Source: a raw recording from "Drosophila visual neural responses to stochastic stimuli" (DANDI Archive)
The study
The authors change ion channel expression in single cell types of the fly motion-detection circuit and ask how the timing of excitatory and inhibitory inputs to the direction-selective T4 (light edges) and T5 (dark edges) cells relates to speed tuning. Tm3 is one of the excitatory medulla inputs to T4.

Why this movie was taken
It is one of many recordings, from different flies, collected to measure responses of identified cell types with and without channel manipulation; it was not chosen for what it shows and may be uneventful. A living female fly expresses the bacterial sodium channel NaChBac in Tm3. Two-photon imaging (930 nm) of Tm3 in the optic lobe; GCaMP6f brightens as calcium rises. One grey fluorescence panel, fixed contrast; no structures are labelled. The clip is an excerpt (raw frames 725-1504 of 11577): 195 frames, 0-59.69 s, 4 raw frames averaged per frame, about 0.31 s apart at the stated 13 Hz (the series header says 3 Hz, taken as an error). The session used visual stimuli, but their content and timing in this clip are not stored. Stripes or uniform flicker are probably stray stimulus light. Stored frames appear motion-corrected, so black margins and jumps are possible; bleaching is uncorrected. Scale and orientation are unknown.

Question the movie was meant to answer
How does calcium fluorescence in NaChBac-expressing Tm3 neurons behave over time, and where in the field, during a session with visual stimulation?

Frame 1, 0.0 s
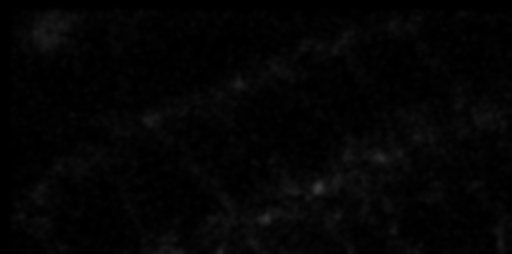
Tm3 neurons are columnar cells of the fly's optic lobe that repeat across the map of visual space. From other work, each takes light-increment signals, largely from the lamina neuron L1, through arbors in the outer and middle medulla, and sends its axon through the deepest medulla layers, where it excites T4 dendrites, and on to the lobula. Tm3 mostly signals with graded voltage: brightening depolarizes it, voltage-gated calcium channels open, and GCaMP6f brightens in its arbors and terminals. These flies add NaChBac, a voltage-gated sodium channel that inactivates slowly, so depolarization could be amplified or prolonged. The experiment asks whether that changes the size and timing of what Tm3 delivers to T4.

At this moment the Tm3 population is at low calcium, or simply expresses little indicator: most neurites barely rise above background. Faint signal follows two roughly parallel, punctate bands, with a thin process slanting between them, as expected if arbors of neighbouring columns line up in separate neuropil layers, though which layers cannot be told. The brightest spots, in the lower band, are probably varicosities or terminals with more calcium or more GCaMP. One frame cannot separate resting level from activity, nor show NaChBac's effect.

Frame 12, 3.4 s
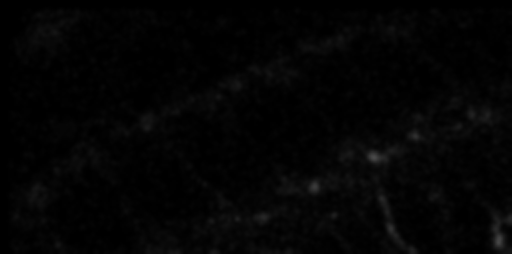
One or two Tm3 cells have probably just depolarized while their neighbours stayed quiet. Before that the population was still relaxing: from 0 to 3.1 s calcium drifts down in the brighter lower-band varicosities and in the slanting process between the bands, and the diffuse patch away from the bands dims too. That slow, shared decay looks like the tail of a response that peaked before the clip began. Then, at 3.4 s, a neurite leaving the far side of the lower band brightens along its visible length, together with the varicosity at its head. A second neurite near the field edge brightens too, and a few spots along the adjoining band rise more weakly. Varicosities farther along that band and the upper band barely change.

The first neurite was already faintly visible, which favours calcium entering through voltage-gated channels over a process newly moving into focus. Such confinement would fit light reaching a few columns, or spontaneous activity that NaChBac could amplify; without stimulus timing or a control, neither can be chosen.

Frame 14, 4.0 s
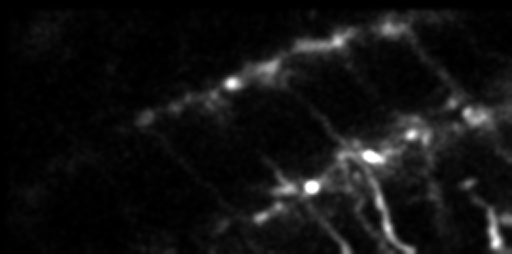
The Tm3 population is now depolarizing column after column, and calcium rises in both bands of each recruited column. By 3.7 s the columns nearest the two early neurites are bright. By 4.0 s the response reaches further along both bands toward the quiet end: varicosities that had been dim become among the brightest, while those near the starting edge mostly plateau. Thin axon-like processes joining the bands also emerge, as expected if depolarization spreads through each cell and opens calcium channels in all its compartments.

Because neighbouring columns view neighbouring points in space, this ordered advance is probably a bright edge crossing the visual field; columns differing in latency or spontaneous spread are alternatives. The farthest columns stay dark. Landmarks hold position, which argues against a focal shift. The activity at 3.4 s now looks like the leading edge of this response rather than one or two isolated cells. NaChBac's contribution cannot be judged without controls.

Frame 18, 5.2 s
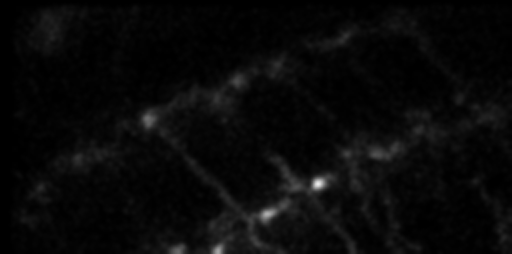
The calcium response keeps moving across the Tm3 columns while the first ones recruited recover, so it now travels as a band with a leading and a trailing edge. At 4.3-4.6 s the columns that were still dim at 4.0 s reach their peak: a varicosity in the upper band, the axon-like process running from it to the lower band, and varicosities beyond it brighten together. By 5.2 s weak signal reaches the farthest upper-band columns, which were late rather than unresponsive.

Columns at the starting edge fade from 4.3 s and are nearly dark by 5.2 s, presumably as calcium channels close and calcium is pumped out. The trailing edge moves about as fast as the leading one, so each upper-band column stays above half its peak for only about 0.7-1.1 s, whenever it was recruited. This order fits a moving bright edge or bar exciting each column briefly, and a transient response to light onset is what other work reports for Tm3 (PMC12672718). NaChBac does not hold calcium high for many seconds here, though milder prolongation cannot be excluded without controls.

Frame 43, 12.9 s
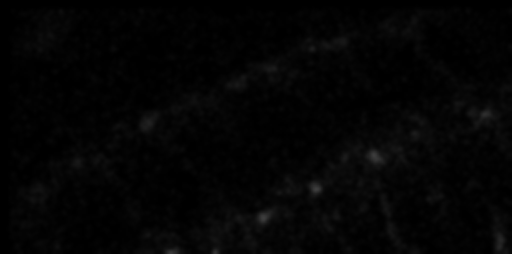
The Tm3 population has returned to low calcium and stays there for several seconds, so the travelling response was a single transient. The columns recover in the order in which they were recruited: the last ones, at the far end of the upper band, fall through half of their peak only near 5.5-5.8 s, more than a second after the starting side. Each cell therefore seems to follow its own local drive, as expected if a bar or edge passes on, rather than all of them losing drive together. By 6.5 s both bands and the axon-like processes have dimmed strongly. Closing calcium channels and calcium extrusion probably complete each column's fall, which has a time constant of about half a second to 0.8 s. The diffuse patch away from the bands also brightened during the wave but takes several seconds to fade, as an out-of-focus cell body with slow calcium clearance might. No second wave appears before 12.9 s, so NaChBac does not sustain calcium or visibly re-ignite the population here.

At 12.9 s several lower-band varicosities brighten modestly, with a weaker rise at one upper-band varicosity, while the long process between the bands stays almost invisible. This may be the start of another depolarization, showing first where calcium channels or GCaMP are concentrated. It is still small, and a slight focal shift could also produce it.

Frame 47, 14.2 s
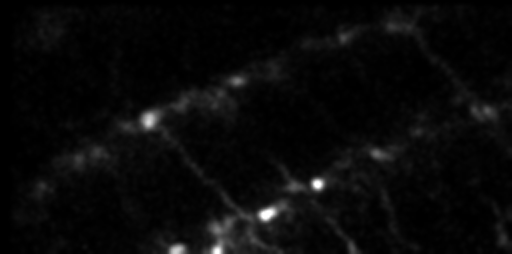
A second depolarization is recruiting the Tm3 population, so the small rise at 12.9 s was probably its start rather than a focal shift. It has two phases. By 13.2-13.5 s calcium rises modestly in both bands along most of the array, most in the columns recruited last by the first wave but also in a few varicosities near the side that led it, and faint axon-like processes reappear. At 13.8 s this signal stalls or dips on the former leading side. It then jumps at 14.2 s at the opposite end: the far columns of both bands and the large upper-band varicosity reach their peaks, and the process running from it brightens, while upper-band columns nearest the former starting side are still at about a tenth to a quarter of theirs.

The weak first phase suggests a small drive shared by many columns, such as a slight change in overall brightness. The strong second phase is graded across the array, so it looks like the front of a wave entering from the far end. The steep rise could reflect stronger input or sodium-current amplification by NaChBac; neither can be settled without stimulus timing and controls.

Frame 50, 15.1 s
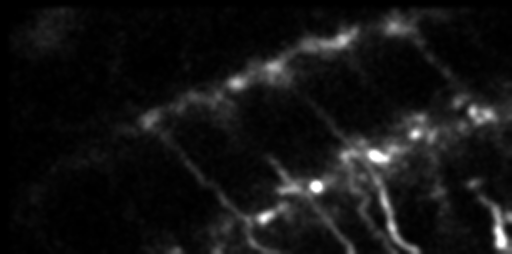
The second Tm3 response is now sweeping across the columns in the opposite direction to the first. At 14.2 s calcium is highest in the columns recruited last before; they then fade while central varicosities peak around 14.5-14.8 s. By 15.1 s the lower-band varicosities toward the former starting side are among the brightest, and the two neurites that led the first response are among the last to light up. The upper band shifts the same way, and an axon-like process joining the bands emerges mid-field. The front takes about a second to cross, close to the first wave's pace.

Because the same cells fire in reversed order, fixed latency differences cannot explain both waves; a bright edge or bar moving the opposite way probably does. Slight movement may explain the smeared varicosities at 14.5 s, but not this sequence. Early columns dim within about a second, so NaChBac again leaves no multi-second calcium plateau.

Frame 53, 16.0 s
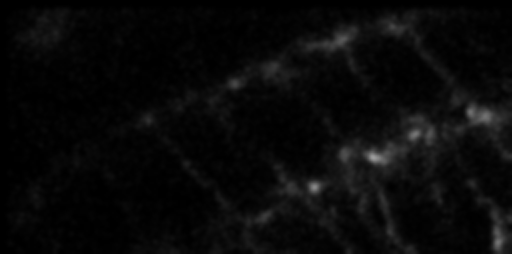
The second Tm3 wave finishes its sweep, and calcium leaves the columns in the same order in which it entered them. Up to 15.7 s columns recruited early in this wave fade in both bands and along their axon-like process, while columns toward the former starting side stay bright. There, the process joining the bands strengthens and another emerges from the upper band beside it, so the last cells are still being depolarized.

The far columns fall through half of their peak at about 14.4-14.8 s, the central ones near 15.5 s and the starting-side ones at 15.9-16.1 s. Each column is thus active for roughly a second, which again fits a local drive that moves on, followed by calcium extrusion. Between 15.7 and 16.0 s almost every bright site also drops by about half in one step, but the image softens in that frame, so slight blur or focus loss probably exaggerates a fall already under way. The diffuse patch, which brightened with this wave too, declines far more slowly. NaChBac does not keep even the last-recruited cells at high calcium.

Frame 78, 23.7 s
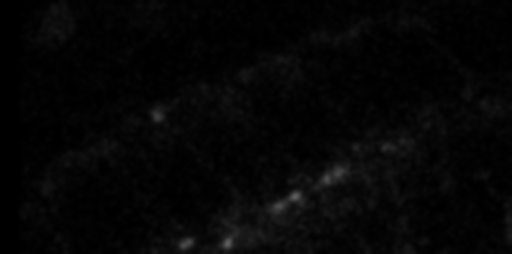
The Tm3 population finishes its recovery and stays at low calcium for several seconds, with a new response perhaps just starting at the end. By 17.2 s the varicosities and processes of both bands have dimmed further, and the two neurites that led the first response keep a residue that largely fades by 18.5 s. Such a tail fits calcium extrusion and GCaMP6f unbinding in the last cells recruited; NaChBac does not re-ignite the network.

At 22.5 s, and again at 23.1 s, a central lower-band varicosity, its neurite and the neurite near the field edge brighten slightly; at 23.1 s other parts of both bands become clearer as well. Each rise lasts a single frame, so it is too weak and brief to separate from a focal change.

By 23.7 s the brain has moved sideways: the diffuse patch and upper-band varicosity are displaced and an empty margin appears, and some varicosities in the lower-band row are probably doubled by movement within the averaged frame. Even so, the gain is graded. Lower-band varicosities at the far end, two upper-band sites there and the long process joining them rise to about a tenth to a quarter of their usual peak, while columns near the first wave's starting side do not change. A rise in both bands at one end favours new calcium entry there over movement alone.

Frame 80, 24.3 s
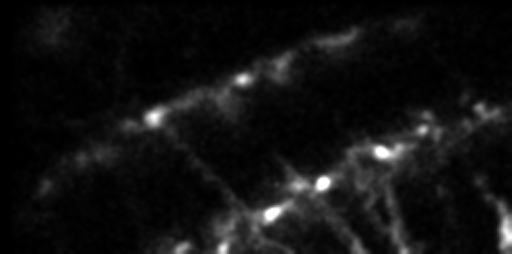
The Tm3 population is depolarizing a third time, in a fast sweep that starts at the far end and runs opposite to the first wave. By 24.0 s the far lower-band varicosities are already at their peak and the large far upper-band varicosity is half-way up, while the columns nearest the first wave's starting side are still at rest. By 24.3 s calcium has risen along most of the upper band, the axon-like process joining the bands and more neurites beyond the lower band, and the starting-side columns are just beginning to follow.

The front needs only about half a second to cross, roughly twice as fast as the second wave, so it looks almost simultaneous at this sampling rate. A bright edge moving faster, or at a different angle to the row of columns in view, could produce this. One exception is the neurite near the field edge, which brightens early, perhaps because its parent cell views another part of the field. The diffuse patch brightens together with the far columns, so it probably contains responding Tm3 tissue rather than inert background. NaChBac could steepen the rise, but the brightest varicosities are near display saturation and no control is available.

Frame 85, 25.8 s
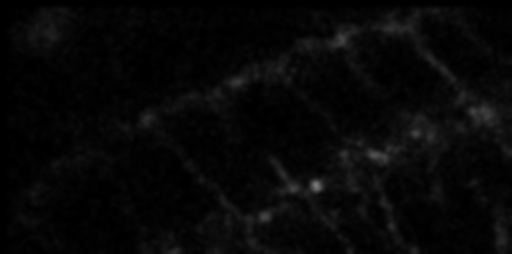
The third Tm3 wave completes its fast crossing, and calcium then falls in the same order. Across nearly all columns the peak comes close to 24.6 s, with both bands, the axon-like processes joining them and the neurites beyond the lower band all bright, as expected if voltage spreads through whole cells. Lower-band varicosities at the far end have already dimmed by then, while columns toward the first wave's starting side are still rising. The joining process there strengthens until about 25.2 s and remains among the clearest at 25.8 s.

The far columns fall through half of their peak at about 24.6-24.9 s and the starting-side ones at about 25.2-25.4 s. This trailing edge follows the leading edge, so a moving pattern that excites each column for about a second explains both better than a uniform brightening and darkening would. The early brightening of the field-edge neurite does not fit neatly, and alternating sharpness suggests slight motion affects the thin processes.

One round varicosity stays bright longer, perhaps from higher peak calcium or more GCaMP, or because its true peak is hidden by display saturation; NaChBac produces no multi-second plateau.

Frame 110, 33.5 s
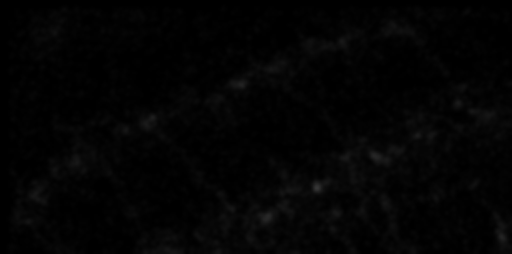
The Tm3 population completes its recovery and then rests at low calcium for about six seconds. By 27.1 s both bands have dimmed strongly, and the process joining them on the first wave's starting side, still clear at 25.8 s, has nearly vanished. Those last-recruited cells therefore also clear calcium within about a second. The round varicosity keeps only a weak signal that persists at rest, which suggests more GCaMP or higher resting calcium there rather than prolonged firing. NaChBac does not re-ignite the population in the frames shown.

The diffuse patch away from the bands behaves differently: it brightened with the third wave and needs several seconds to fade, reaching its resting level only around 31-32 s. It did the same after the first two waves. Such slow clearance would suit a large compartment, probably a Tm3 cell body lying out of focus, because a cell body has little membrane for its volume. At 33.5 s several varicosities and faint processes look slightly clearer, but no more than earlier fluctuations. The three responses began roughly ten seconds apart, which suggests repeated stimulation, so this could be another onset, but that is a guess.

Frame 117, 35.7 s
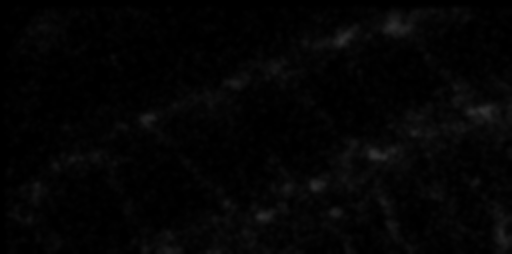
A fourth Tm3 depolarization is probably beginning on the side where the first wave started. The slight clarity at 33.5 s was not its onset, because both bands dim again at 33.8-34.2 s. From 34.5 s, lower-band varicosities toward that side and the two neurites that led the first wave become clearer, though unevenly. At 35.7 s calcium rises at two neighbouring upper-band sites on that side and in the outermost lower-band varicosity. The process joining the bands there is at most faintly visible, and columns toward the opposite end stay near rest.

Signal rising in both bands of the same columns fits calcium entry into whole cells. If it advances across the columns, this would repeat the first wave's direction, as expected for a bright edge entering from that side. The rise is still weak, and the central lower-band varicosity, brightest at 35.1-35.4 s, has already dimmed slightly, so focal fluctuation may contribute. The roughly ten-second spacing supports repeated stimulation, but nothing here isolates NaChBac's effect.

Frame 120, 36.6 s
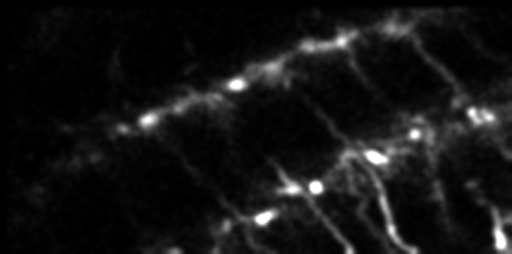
The fourth Tm3 depolarization has become a full wave, running across the columns in the same direction as the first, so the weak rise at 35.7 s was probably its onset. At 36.0 s calcium is up at the starting side in both bands and in the process joining them. The response reaches central varicosities by 36.3 s, then the large far upper-band varicosity, its long axon-like process and the far lower-band varicosities by 36.6 s. The outermost columns remain dim, while upper-band sites at the starting side have nearly plateaued.

The main advance takes about 0.6 s, faster than the first wave, which suggests a faster bright edge travelling the same way, or one crossing the row of columns at a different angle. The neurite that led the first wave brightens about 0.2 s before the varicosity at its head. In the second and third waves, which ran the other way, this neurite lagged the same varicosity by 0.1-0.5 s. Intrinsically faster calcium loading in thin processes would give a lead in both directions, so the neurite more probably belongs to a different cell whose view lies farther toward the starting side. Sharper detail at 36.6 s may partly reflect focus, but not the ordered spread. NaChBac could steepen the rise; no control shows this.

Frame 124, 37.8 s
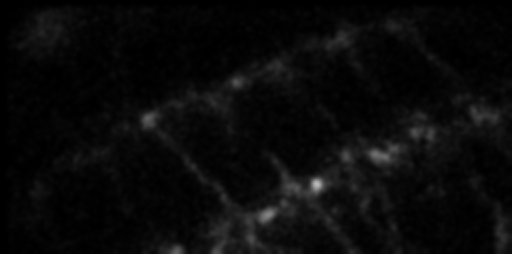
The fourth Tm3 wave reaches the far columns and then calcium falls across the population, with the last-recruited cells recovering last. By 36.9 s the starting side is already fading, while the outermost upper-band columns and far lower-band neurites gain signal. The long axon-like process of the far upper-band varicosity is clearest at 37.2-37.5 s and still visible at 37.8 s, when most other processes are nearly lost. This order fits a bright edge passing on. Here, however, recovery is more compressed than recruitment: the upper-band columns rise over about 0.8 s but fall through half of their peaks within about 0.4 s of one another, so in this wave a shared loss of drive may cut the response short.

The neurite that led the wave also dims first, well before the varicosity at its head. It has done so in the earlier waves too, whichever way they ran, so thin processes, with more membrane per volume, may clear calcium faster, though display saturation hides early decline in varicosities. The diffuse patch brightens as the wave reaches the far side and outlasts it, as in every earlier response, which points to slow calcium in responding tissue rather than a change of focus. NaChBac again leaves no multi-second plateau; the round varicosity's residue matches its brighter resting level.

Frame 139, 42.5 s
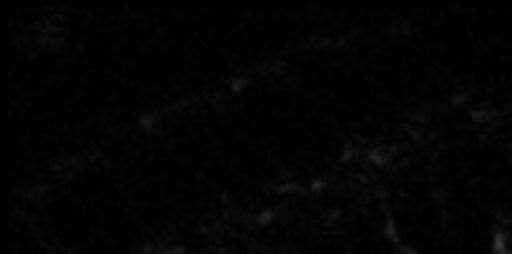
The Tm3 population completes its recovery from the fourth wave and rests at low calcium. Most of the fall happens by 38.8 s in both bands, and a slower tail reaches near-baseline by about 40 s, as expected when calcium entry stops and extrusion and GCaMP6f unbinding clear the remainder. The long axon-like process of the last-recruited column keeps a trace until 39.4 s. The round varicosity dims steeply but remains faintly visible at rest, as before, and NaChBac does not re-ignite the population.

At 42.5 s the two neurites beyond the lower band that led the first wave stand out again, the field-edge one most, while both bands and the joining processes stay near rest. This could be the first sign of another depolarization entering from that side. However, it is one frame, comes sooner than the roughly ten-second spacing predicts, and another faint process appears at the opposite end, so a small focal shift is equally plausible.

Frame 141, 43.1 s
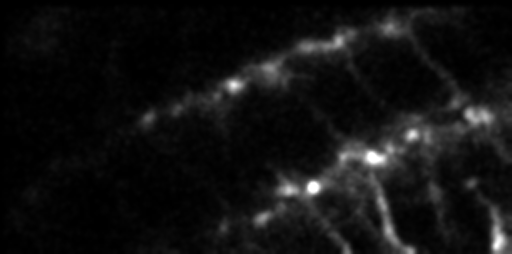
A fifth Tm3 depolarization sweeps in from the side where the first wave started, and it rises at least as abruptly as the first did. The two neurites seen at 42.5 s were therefore probably its onset rather than a focal shift, and the responses are not evenly spaced at ten seconds: this one comes about 6.5 s after the fourth.

Within one frame, by 42.8 s, calcium climbs from near rest in both bands, the joining process and the neurites across the starting and central columns. By 43.1 s the leading neurites and starting-side varicosities have begun to fade, while farther upper-band varicosities and the next lower-band ones gain signal. The outermost far columns stay dark.

That sequence repeats the first wave almost frame by frame, 39.1 s later, down to the two neurites that lead it. A bright edge moving the same way at the same speed, shown again by a repeating stimulus, is the likeliest drive; spontaneous waves would hardly reproduce themselves so closely. Rising in both bands together argues for whole-cell calcium entry. NaChBac could sharpen such an onset, but so could a strong stimulus, and the brightest varicosities are saturated.

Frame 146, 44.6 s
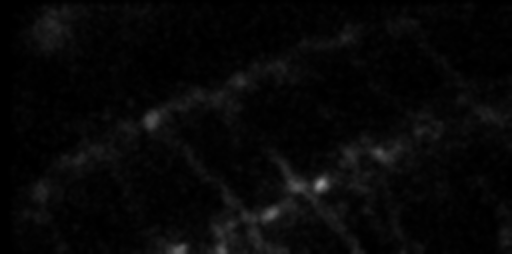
The fifth Tm3 wave crosses to the far columns, and calcium then falls along the array in the same order. At 43.4 s the elongated lower-band varicosity jumps to saturation, and the long axon-like process from the far upper-band varicosity emerges. That varicosity and the far lower-band arbors peak around 43.7 s, while the starting side is already fading. Weak signal then reaches the outermost upper-band columns by 44.0 s. Crossing takes about 0.7 s along the lower band and 1.2 s along the longer stretch of upper band, like the first wave and slower than the fourth.

Recovery follows recruitment order, as expected when an edge leaves each column: the starting side falls through half of its peak near 43.6 s and the large far upper-band varicosity near 44.2 s, while the outermost columns are still near their weak peak. Between 44.3 and 44.6 s nearly every bright site drops further together, but the image softens in that frame, so blur probably adds to the ongoing fall. The diffuse patch again brightens as the wave reaches the far side and outlasts it. As it has done so in all five responses, it is probably late-responding tissue out of focus, with slow calcium clearance. NaChBac again leaves no multi-second plateau.

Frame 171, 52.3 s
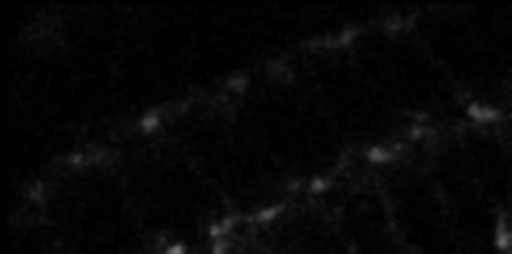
The Tm3 population recovers from the fifth wave, rests for several seconds, and is then probably depolarizing a sixth time. By 45.8 s both bands have dimmed steeply. The central joining process fades next and is lost by 47.1 s, leaving low calcium until about 51.7 s, so NaChBac does not re-ignite these cells.

At 51.1 s a few upper-band varicosities and the long axon-like process are marginally clearer, within earlier fluctuations. From 52.0 s, and more clearly at 52.3 s, varicosities brighten across both bands, together with the field-edge neurite, while processes joining the bands stay faint. The gain is largest at the far end, at about a fifth to a half of the usual peak, and weaker toward the first wave's starting side.

This weak, broad rise closely matches the one that preceded the second wave, 39.1 s earlier. A focal shift would hardly recur on that schedule, so it is probably calcium entry driven by a repeated, weak and spatially broad change in light. It shows first in varicosities, as the second and third responses did, perhaps because calcium channels or GCaMP are concentrated there.

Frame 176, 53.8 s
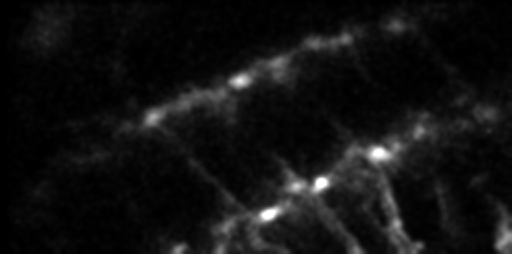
The sixth Tm3 response develops into a wave running opposite to the first, as the second did. After a weak rise in many columns up to 52.6 s, calcium climbs at the far side by 52.9-53.2 s, in the far upper-band varicosity, its long axon-like process and the elongated lower-band varicosity. Meanwhile, starting-side varicosities and the field-edge neurite dim, so the broad early drive is brief and separate from the wave that follows. The steep step comes at 53.5 s: central varicosities in both bands, and neurites beyond the lower band, brighten together. By 53.8 s the far columns fade while starting-side arbors and neurites still gain signal.

The weak broad rise, the stall and the reverse sweep repeat the second response in order and timing, 39.1 s after it. A bright edge moving in the reverse direction, shown again, is the likeliest drive. Brain movement splits one varicosity at 53.2 s and shifts the tissue slightly at 53.5 s, but cannot explain this sequence. The abrupt step could reflect NaChBac amplification or simply stronger input.

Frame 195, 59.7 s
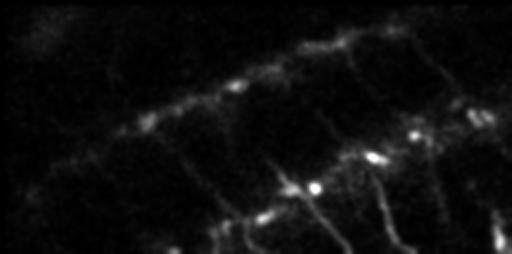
The sixth Tm3 wave reaches the starting-side columns, but this time the population does not fall back to rest. By 54.2 s, varicosities and joining processes on that side are at or near their peak, and by 54.5 s the far columns have dropped to about a tenth to a third of theirs, as expected when a reverse wave passes on. From 54.8 s the far columns brighten again to roughly their first peak: the far upper-band varicosity and its axon-like process return and the outermost columns reappear, while the starting side stays high. By 55.7 s calcium is high in nearly every column. This is a second drive, arriving before the first has decayed on the starting side. Up to 54.5 s the response repeats the second wave; from then on the two part, since the second simply ended.

Calcium then declines over roughly three seconds, yet many processes remain visible at 58.8 s, and at 59.7 s nearly all columns brighten again in both bands. Each of the earlier five responses recovered within a couple of seconds, so calcium is elevated for several seconds only here. Sustained, repeated or full-field light, or slow NaChBac current, could maintain calcium entry; because the same cells recovered quickly after the matching second wave, a changed stimulus is more likely than NaChBac alone. Sharper focus may add to it: at 59.7 s the long axon-like process dims while other neurites brighten. The clip ends with recovery incomplete.

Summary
Tm3 neurons form an array that repeats across visual space, each cell pooling L1 input from several neighbouring columns (PMC4496578). Other work shows that brightening depolarizes them transiently and that they drive T4. GCaMP6f reports calcium in two bands of arbors, the axon-like processes joining them, and neurites beyond the lower band.

The clip opens in the tail of an earlier response. The population then depolarized six times, 6-12 s apart. The first (from 3.4 s), fourth (35.7 s) and fifth (42.5 s) responses crossed the columns in one direction; the second (12.9 s), third (23.7 s) and the start of the sixth (52.0 s) ran in reverse. Crossing took about a second, but only about 0.5-0.8 s in the third and fourth. In the first, second, third and fifth, columns recovered in the order of recruitment, each active for about a second; the fourth ended more nearly together.

Up to 54.5 s the pattern repeats itself after 39.1 s: the fifth response copies the first, and the sixth begins as a copy of the second, including its weak broad prelude. From 54.8 s a further drive re-excited the far columns, and calcium had not recovered at 59.7 s.

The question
The movie answers this well for where and when calcium rises: in brief, ordered waves across both bands, their joining processes and the lower neurites (3.7-5.2 and 14.2-15.7 s for opposite sweeps, 24.0-24.6 s for a fast one, 27.1-33.5 s for rest). The waves are almost certainly stimulus-driven. Besides the 39.1 s repeat, a second NaChBac fly recorded over an overlapping stretch of its session shows waves offset by 28.0 s, against 27.8 s expected from the frame numbers. Bright edges moving in several directions would explain alternating order and two crossing speeds, but the stimulus itself is not stored.

NaChBac's effect cannot be measured. The two control clips come from later in their sessions and show nearly synchronous activity for about five seconds in every ten, so probably a different stimulus. Sampling at 0.31 s, display saturation and slight blur limit kinetics and amplitude. Layer identity remains unknown.

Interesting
1. The same columns fire in either order, and the whole sequence recurs (3.4-5.2 against 42.5-44.6 s; 12.9-14.8 against 52.0-53.8 s). Recruitment therefore follows the position of the input rather than fixed latencies or spontaneous spread. Confident; test by mapping receptive fields and aligning responses to edges of known direction.

2. A thin neurite beyond the lower band leads its nearest varicosity in the fourth wave (by 0.2 s) but lags it in the second and third (by 0.1-0.5 s). It probably belongs to a different cell viewing a neighbouring point, rather than loading calcium faster. Moderate confidence, as the varicosity saturates; test with single-cell labelling and unsaturated, faster imaging.

3. A diffuse patch away from the bands brightens in every response and fades with a time constant of about 3-4 s, against 0.5-0.8 s in the arbors. It may be an out-of-focus cell body with slow clearance. The slow decay is clear, the identity a guess; test with a focal stack and a structural marker.

4. The sixth response outlasts the others (54.8-59.7 s) although it began as a copy of the second. A changed stimulus is the likeliest cause; slow NaChBac current could help, since this channel inactivates 10-100 times more slowly than eukaryotic sodium channels, yet it lowers excitability in some fly neurons (PMC12487611). Test with matched stimuli in control and NaChBac flies, and voltage recording.

